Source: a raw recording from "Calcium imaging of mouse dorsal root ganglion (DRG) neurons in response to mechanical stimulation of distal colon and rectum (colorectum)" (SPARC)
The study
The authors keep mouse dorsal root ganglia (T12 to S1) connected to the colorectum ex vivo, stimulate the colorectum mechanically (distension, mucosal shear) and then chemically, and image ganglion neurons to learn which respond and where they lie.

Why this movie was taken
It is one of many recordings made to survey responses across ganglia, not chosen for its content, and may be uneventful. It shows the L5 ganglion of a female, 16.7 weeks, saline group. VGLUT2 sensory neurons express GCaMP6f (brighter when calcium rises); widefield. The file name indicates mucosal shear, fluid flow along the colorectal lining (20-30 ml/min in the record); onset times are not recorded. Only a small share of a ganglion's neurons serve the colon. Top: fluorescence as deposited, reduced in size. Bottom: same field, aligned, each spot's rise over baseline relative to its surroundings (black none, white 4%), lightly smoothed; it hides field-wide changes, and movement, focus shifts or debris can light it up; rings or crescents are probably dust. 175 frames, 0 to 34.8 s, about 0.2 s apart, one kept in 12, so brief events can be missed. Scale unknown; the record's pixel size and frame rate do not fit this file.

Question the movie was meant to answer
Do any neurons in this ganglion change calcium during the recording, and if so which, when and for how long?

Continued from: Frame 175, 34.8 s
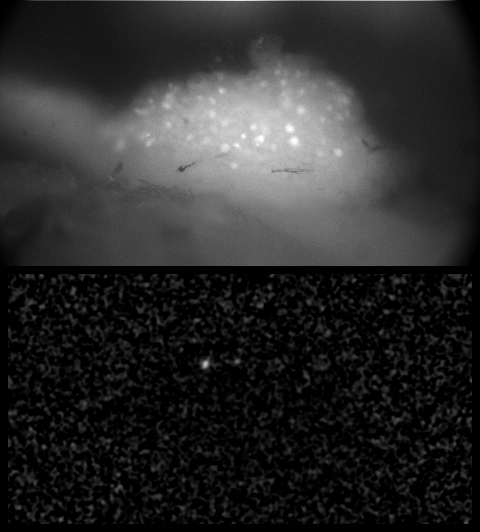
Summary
Sensory neurons in the L5 ganglion carry spikes from peripheral endings toward the spinal cord. Spikes that invade the soma open voltage-gated calcium channels, and GCaMP6f brightens until pumps and buffering clear the calcium. Here five neurons did this at staggered times while most stayed quiet. At 0 s a small flank neuron and a middle neuron were already raised; the middle one recovered by about 1.4 s and the flank one by 4.4 s. A dome-edge neuron fired brief events near 1.4, 3.6, 4.4 and 8.0 s and again from 26.2 to 29.5 s. The flank neuron rose again near 13 s, peaked around 16 s, stayed high, declined from about 22.5 s and recovered by about 28.8 s, probably through repeated spiking. The middle neuron fired briefly at 25.2 s and again from 30.6 to 32 s. An upper-middle neuron rose near 29 s and 33.8 s, with probable small rises near 8.6 and 27 s. A trunk-side neuron rose at 30.6 s and stayed raised to the end. Drifting debris explains the moving signals.

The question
Yes, a few neurons change calcium, but the movie answers only partly. The flank neuron is clearest: raised at 0 s, at baseline from about 5 to 12.6 s, and raised from about 13 to 28.8 s, by up to about 14%. The trunk-side neuron, raised from 30.6 s and still at 34.8 s, is also clear. The dome-edge, upper-middle and middle neurons change briefly but repeatedly, each at one fixed spot in tissue that does not move. Start or end times are missing for cells active at the recording's limits, brief events may be missed, and durations rest on a frame timing the record does not confirm. Without shear timing, no response can be assigned to the colorectum. The prior is low: in a similar preparation only 7 of 791 colorectal afferents were in L5, and none of the seven answered shear (PMC6513768). In a distension recording of the same field, the dome-edge, middle and upper-middle neurons also fire, and the dome-edge one fires during shear in another layer, so their activity is not specific to this stimulus.

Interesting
1. The flank neuron climbs for about 3 s, stays high with a slow sag and a slight second rise, then recovers with the same time constant, near 3 s, as at the start. A single early load would have decayed well before 22 s, so firing probably continued. It could switch between firing and silent states, or be a slowly adapting afferent following a stimulus. I am confident of the time course, not the cause. Soma or axon recording with timed shear, then with the peripheral nerve blocked, would separate these.

2. The dome-edge neuron's calcium repeatedly jumps by roughly 4 to 7% within one 0.2 s step and decays with a time constant near 0.45 s. Single spikes usually give more than 3%, with return to baseline in 1 to 2 s (PMC6513768), so these may be single spikes or tight bursts with a small, quickly cleared load. Confidence that it is a neuron is fairly high; spike number is a guess. Faster imaging with intracellular recording, and sodium-channel block, would test this.

3. The trunk-side and middle neurons rise together at 30.6 s but last different times. The middle one fires alone at other times, so coincidence is likely; a shared stimulus with different adaptation remains possible. Coupling is less likely: dye coupling of neurons to neighbouring satellite glia was absent in 3-month-old mice and appeared only in the 8- to 24-month-old ones (PMC9916822), and this animal is about 4 months old. The trunk-side neuron shows no rise in the distension recording, so it deserves a repeat with timed shear and retrograde tracing from colon.

